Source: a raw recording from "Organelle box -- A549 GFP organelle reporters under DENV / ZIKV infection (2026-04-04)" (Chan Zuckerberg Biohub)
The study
Live A549 human lung adenocarcinoma cells, each well carrying one GFP-tagged organelle marker, were imaged in 3D every 6 h on a spinning-disk confocal under three conditions: uninfected, dengue virus and Zika virus, generally one well each per marker.

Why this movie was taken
It is one of 9 fields from the dengue well (C5) of the RPL36 line; the same marker was filmed in uninfected (C4) and Zika (C6) wells. The collection allows organelle markers to be compared across conditions; nobody chose this field for what it shows. Left: GFP-tagged RPL36, a ribosome marker, as a maximum projection that may not span the whole cell depth, gamma 0.7, fixed contrast, brightest parts may saturate. Right: label-free phase reconstructed from brightfield, one plane. 0.352 µm per pixel. Five frames at 0, 6, 12, 18 and 24 h after the first; filming began a few hours after virus was added, dose not given. No channel reports which cells are infected. Cells can move, divide or detach unseen between frames. Bleaching, drift and focus are uncorrected; fields of one well may overlap and are not independent replicates.

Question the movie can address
Do the distribution and brightness of GFP-RPL36, and the shape and number of cells, change over 24 h in a dengue-exposed well, and how?

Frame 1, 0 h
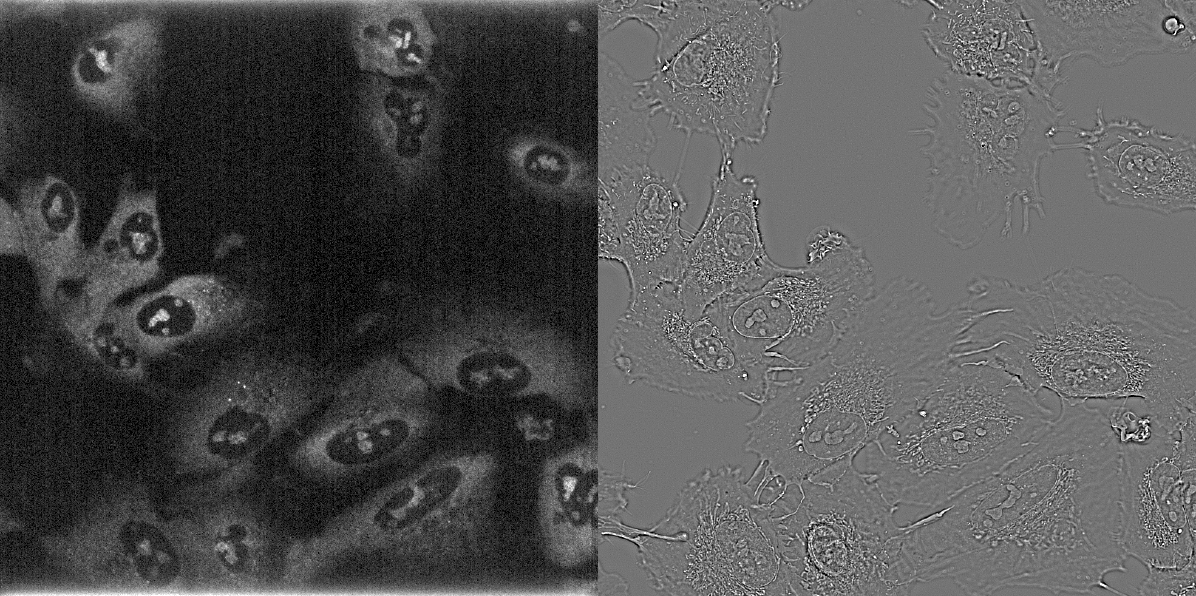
These A549 cells carry GFP on RPL36, a protein of the large (60S) ribosomal subunit, so the tag reports both where ribosomes are built and where they work. From other work, RPL36 is made in the cytoplasm, imported into the nucleus, assembled with rRNA in nucleoli, and exported in pre-60S particles. Both ends of that route show here: nucleoli are bright, often several per nucleus or joined into irregular bodies, the nucleoplasm is dark, and the cytoplasm glows diffusely. The dark nucleoplasm suggests that little tagged protein lingers between import and export.

Dengue has no ribosomes of its own. It translates its RNA genome on host ribosomes at the ER and, in other studies that include A549 cells, represses host translation [PMC5225315]. The experiment asks whether ribosome production or distribution, and cell survival, shift as infection proceeds.

For now most cells look healthy: phase shows them flat and spread, with ruffled or spiky edges, granular perinuclear cytoplasm and open space to grow into. Brightness differs between cells, probably through expression level and thickness. At least two cells have small cytoplasmic puncta beside the nucleus, a few bright ones in one and many faint ones in the other, perhaps lysosomes or aggregates; puncta also occur in uninfected cells of this line. One compact, rough body between spread cells may be a dying cell. Neither identifies infection, which no channel reports.

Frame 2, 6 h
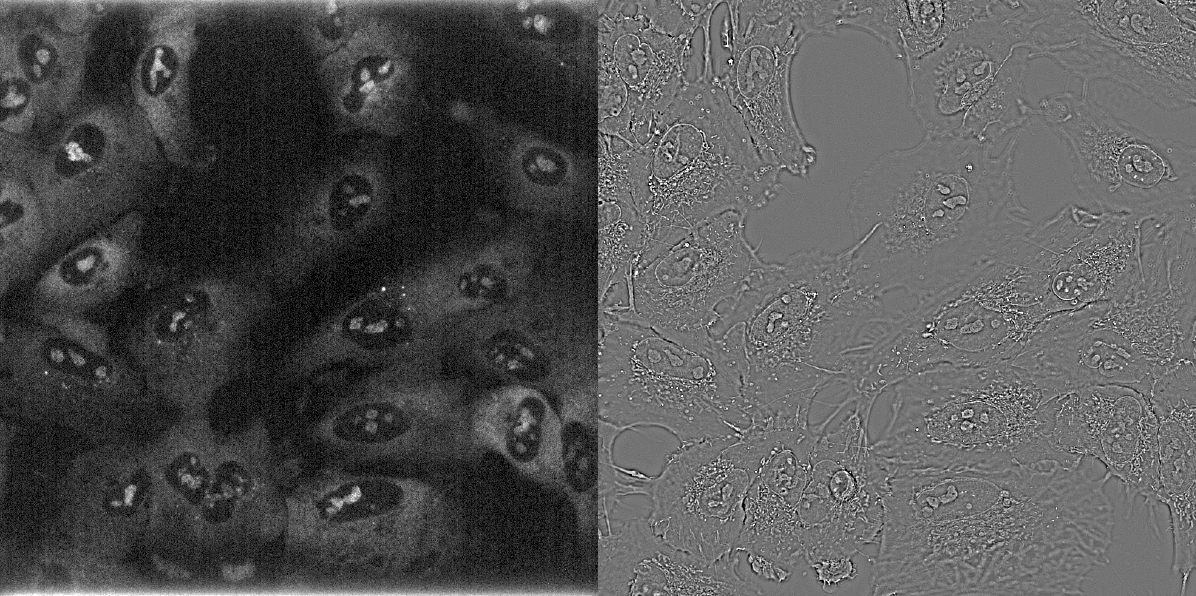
The population keeps growing and spreading: roughly 22 or 23 nuclei now occupy the field, against about 16 before, and thin, broad cells have narrowed the gaps between neighbours. Division and migration could both contribute; at six-hour spacing most cells cannot be matched, and no mitosis was caught.

Ribosome assembly appears to retain its normal layout. RPL36 still concentrates in nucleoli, as separate bodies or joined irregular masses, and the nucleoplasm remains dark, so there is no sign of nucleolar dispersal or of tagged protein building up outside nucleoli. Cytoplasmic RPL36 looks fainter in many cells. Flattening probably spreads the same ribosomes through a thinner layer, as in the likely same cell at upper right; bleaching or focus could also contribute, so this is not evidence of ribosome loss.

Several cells carry perinuclear RPL36 puncta, possibly lysosomes or aggregates. The compact body noted earlier is no longer recognisable, while small rough bodies lie at the lower edge, perhaps dying cells or debris. There is no widespread cell death, and nothing specific to dengue.

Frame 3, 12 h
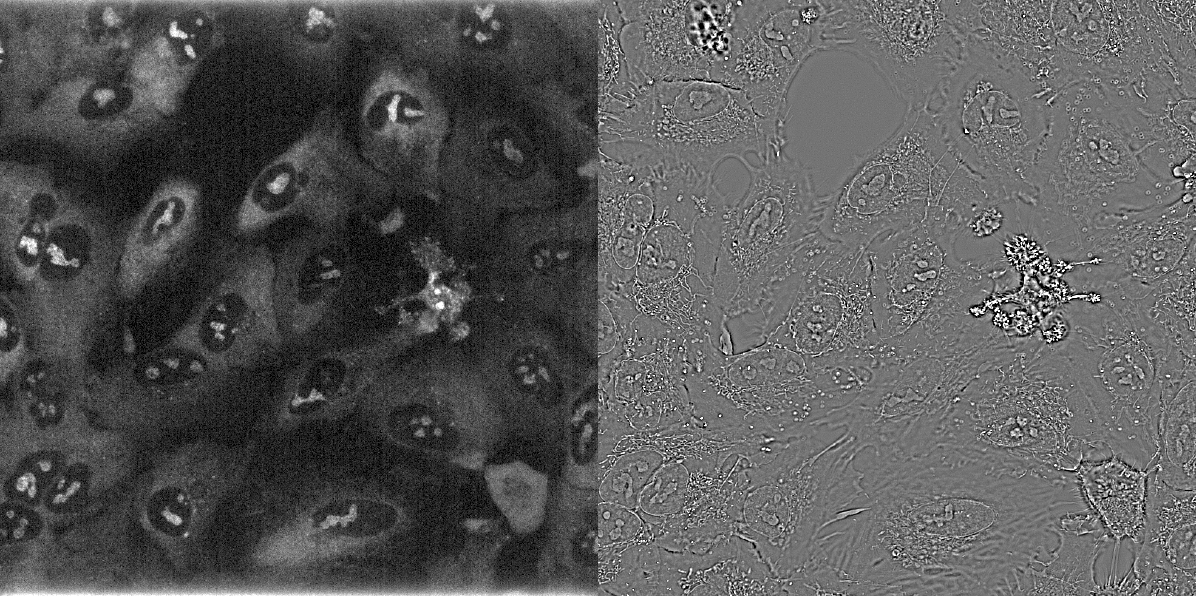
At least one cell has died: a shrunken, blebbed body with trailing strands carries intense, clumped RPL36 signal and no recognisable nucleus or nucleoli. Contraction and fragmentation probably concentrated the tagged protein, so this brightness need not mean more ribosomes. The shape suggests apoptosis, but infection, ordinary culture loss or phototoxicity could be responsible. A second, coarsely mottled body in phase lies over living cells at the upper edge with no matching clump of RPL36; it is probably another dead cell resting above the layer.

The survivors still fill the gaps, with roughly 27 nuclei visible. They keep nucleolar RPL36 and dark nucleoplasm; what is probably the same three-nucleolus cell retains that arrangement and its puncta despite moving. Ribosome assembly thus shows no visible disruption. Cytoplasmic RPL36 looks brighter in several cells, so the earlier dimming is not a steady loss; cell thickness or focus may explain both.

Near the lower right corner, a contracted cell with retraction fibres has nearly uniform RPL36 and no clear dark nucleus. Mitotic entry, with nuclear envelope and nucleoli dismantled, could explain this, as could early death. An uninfected field of this line contains a similarly contracted, uniform cell with a dark bar resembling a chromosome plate, which makes mitosis plausible, but no such bar is visible here and chromosomes are not labelled.

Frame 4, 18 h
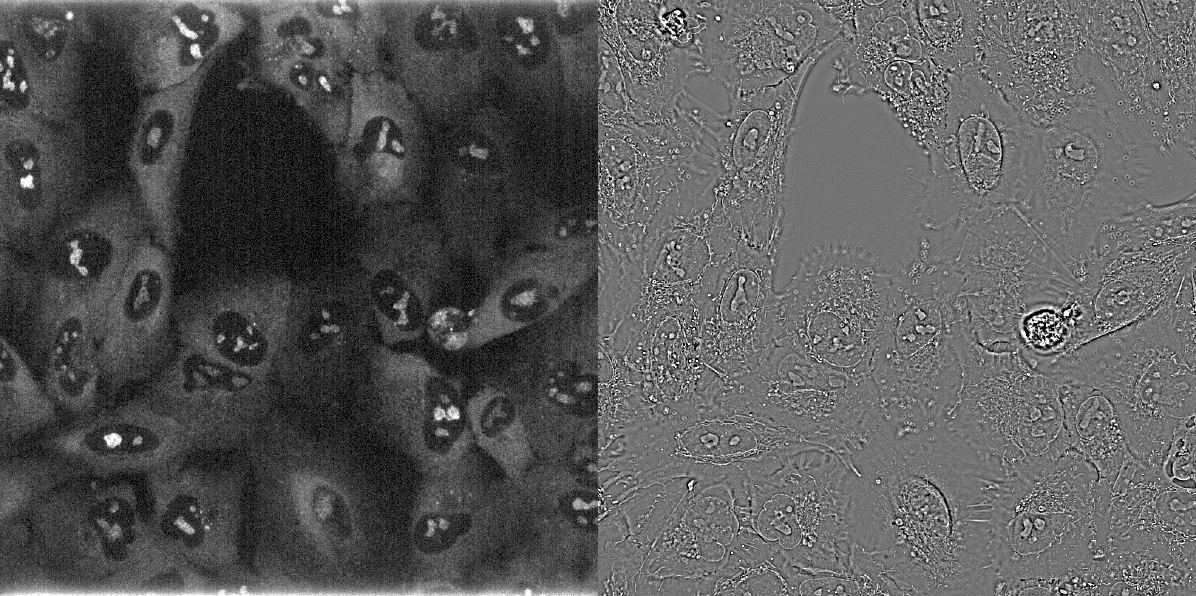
The cells keep rearranging, and crowding rises to roughly 33 visible nuclei, but the sheet does not close evenly. Small gaps have filled while the large upper one has widened, from roughly 1,400 to 2,400 µm², probably because a bordering cell moved away. One neighbour stretches along it with a smooth, taut edge; another faces it with a spiky, probably exploratory margin.

The dead cell's fragments, or another corpse, now form a compact round body beside living cells, still rich in clumped RPL36. A mottled body remains at the upper edge, and another rounded, high-contrast one lies at the right edge, so a few cells are probably being lost while most survive. The contracted cell is no longer identifiable. A small cell lies near its former position, but division, respreading and loss cannot be told apart.

Ribosome assembly keeps its layout: RPL36 remains nucleolar in nearly all cells. Nucleoli look dimmer in the probable three-nucleolus cell and a forked-nucleolus cell, yet bright in close neighbours, so this is cell-to-cell variation, or focus, not general loss. One lower-centre nucleus has blurred nucleoli and less dark nucleoplasm, perhaps because it sits higher or is changing state. Nothing points specifically to dengue.

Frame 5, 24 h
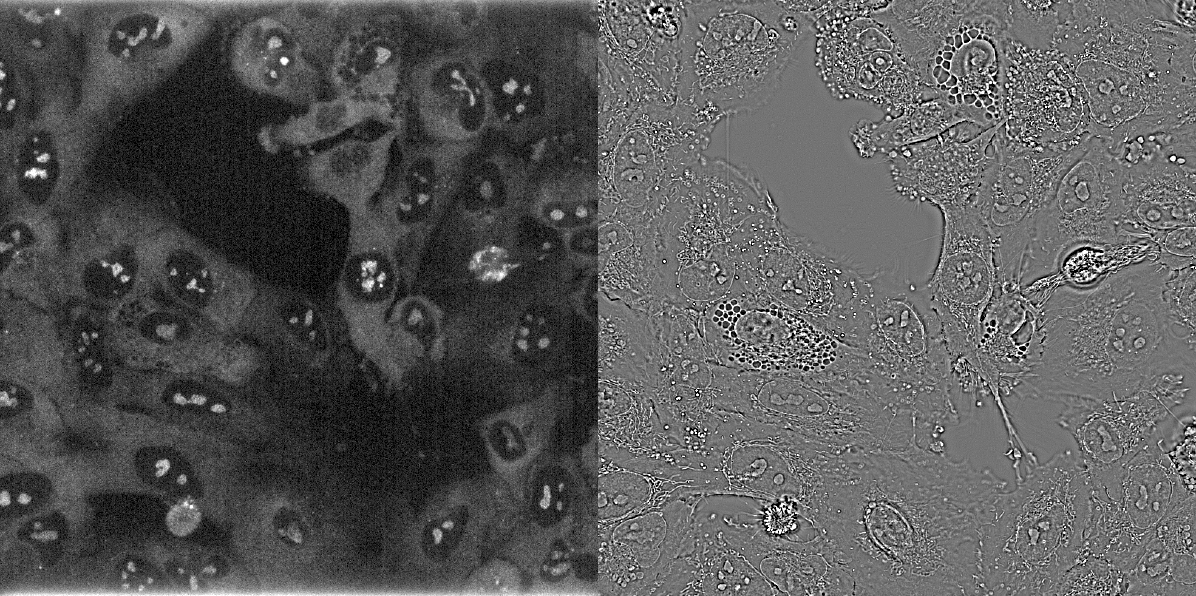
Three cells have developed a new phenotype: large, clear vacuoles, the biggest about 3 µm across, crowd the cytoplasm around their nuclei. In two of these cells RPL36 is excluded from many vacuoles, leaving dark holes, as expected for compartments without ribosomes; in the third the holes are not clear. Swollen ER, endosomes or lysosomes are all possible; ER-derived vacuolation is known from Zika-infected cells [PMC6971992], but stress or macropinocytosis can also cause it. Two uninfected fields of this line at the same time contain no such cell, while another dengue field and a Zika field do, so this is a credible candidate infection effect, though no marker shows that these cells are infected.

The vacuolated cells still keep nucleolar RPL36, as do most neighbours, so vacuolation has not abolished ribosome-assembly sites. The probable three-nucleolus cell has bright nucleoli again, so its earlier dimming was temporary or a matter of focus. Two adjacent cells bordering the gap lack distinct nucleoli and have only faintly dark nuclei. They are probably recent daughters rebuilding nucleoli, since an uninfected field has a very similar pair, though focus or nucleolar stress could explain it.

Crowding increases, with about 38 nuclei, while the upper gap changes shape and a second small opening appears, crossed by a cell's long retraction fibre. A clumped corpse remains beside living cells, a rounded, rough, RPL36-rich body in the lower layer is probably another dying cell, and mottled bodies at the upper and right edges are probably more dead cells.

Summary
RPL36 joins 60S ribosomal subunits in nucleoli and then works in cytoplasmic ribosomes, so the tag shows ribosome assembly sites and the protein-making cytoplasm that dengue must borrow. At 0 h, about 16 mostly well-spread cells show bright nucleoli, dark nucleoplasm and diffuse cytoplasmic RPL36. The layer then fills, with 22 or 23 nuclei at 6 h, about 27 at 12 h, 33 at 18 h and 38 at 24 h, through division, migration or both. Open space falls from about 30% of the field to 3% at 12 h, then rises to 8% by 24 h as the upper gap widens and a second opening appears.

Most cells keep nucleolar RPL36 throughout. Cytoplasmic brightness varies between cells and times, partly with thickness and probably focus. By 12 h one cell has collapsed into RPL36-rich fragments and a probable second corpse lies at the upper edge. A compact corpse lies near the first site at 18 and 24 h, and more probable dead or dying cells appear at 18 and 24 h. Large perinuclear vacuoles become clear in three cells only at 24 h, leaving their nucleolar RPL36 visible.

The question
This movie answers the question partly. RPL36 keeps its nucleolar and cytoplasmic distribution in nearly all cells across all five frames. Exceptions are the contracted cell at 12 h, a nucleus with blurred nucleoli at 18 h, two cells lacking distinct nucleoli at 24 h, and the corpses. In hand-picked cells, the median cytoplasmic signal beside the nucleus fell by about a quarter from 0 to 6 h, then partly recovered; nucleolar signal showed no lasting fall. Neither suggests progressive ribosome loss, though bleaching and focus are uncorrected. Nuclear number rises throughout; cells flatten and crowd, a few die, and three vacuolate at 24 h.

The movie alone cannot attribute any of this to dengue, because it has no infection marker and starts after virus addition. Two uninfected fields also fill up and keep nucleolar RPL36, but at 24 h show no clear vacuolated cell or rounded corpse. Two other dengue fields and a Zika field do contain corpses, and one of those dengue fields and the Zika field contain vacuolated cells. Death and vacuolation therefore look more likely than RPL36 distribution to be linked to infection, but these are single wells. Unchanged RPL36 also does not show unchanged translation: dengue represses host translation in A549 cells in other work [PMC5225315].

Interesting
1. Three cells at 24 h carry crowded vacuoles, many excluding RPL36 in two of them. Swollen ER, endosomes, lysosomes or macropinosomes could produce them. The phenotype is clear, and its absence from two uninfected fields favours a link to infection, with moderate confidence. Staining for dengue NS3 or dsRNA with ER and LAMP1 markers, plus counts in every uninfected, dengue and Zika field, would test it.

2. Two adjacent cells beside the gap at 24 h lack distinct nucleoli and have only faintly dark nuclei. They may be daughters rebuilding nucleoli after mitosis; nucleolar stress or focus could also explain them. I favour daughters, because an uninfected field has a very similar pair at 24 h, though no division was seen. Filming every 10 minutes with histone and fibrillarin labels would decide.

3. Several cells carry small perinuclear RPL36 puncta, clear at 6 h. These could be ribosomes being degraded in lysosomes, or aggregates of the tagged protein. Uninfected cells also carry them, so they are not specific to dengue; confidence in their identity is low. Testing could combine LAMP1 colocalisation, an untagged ribosomal protein, and autophagy-deficient cells.

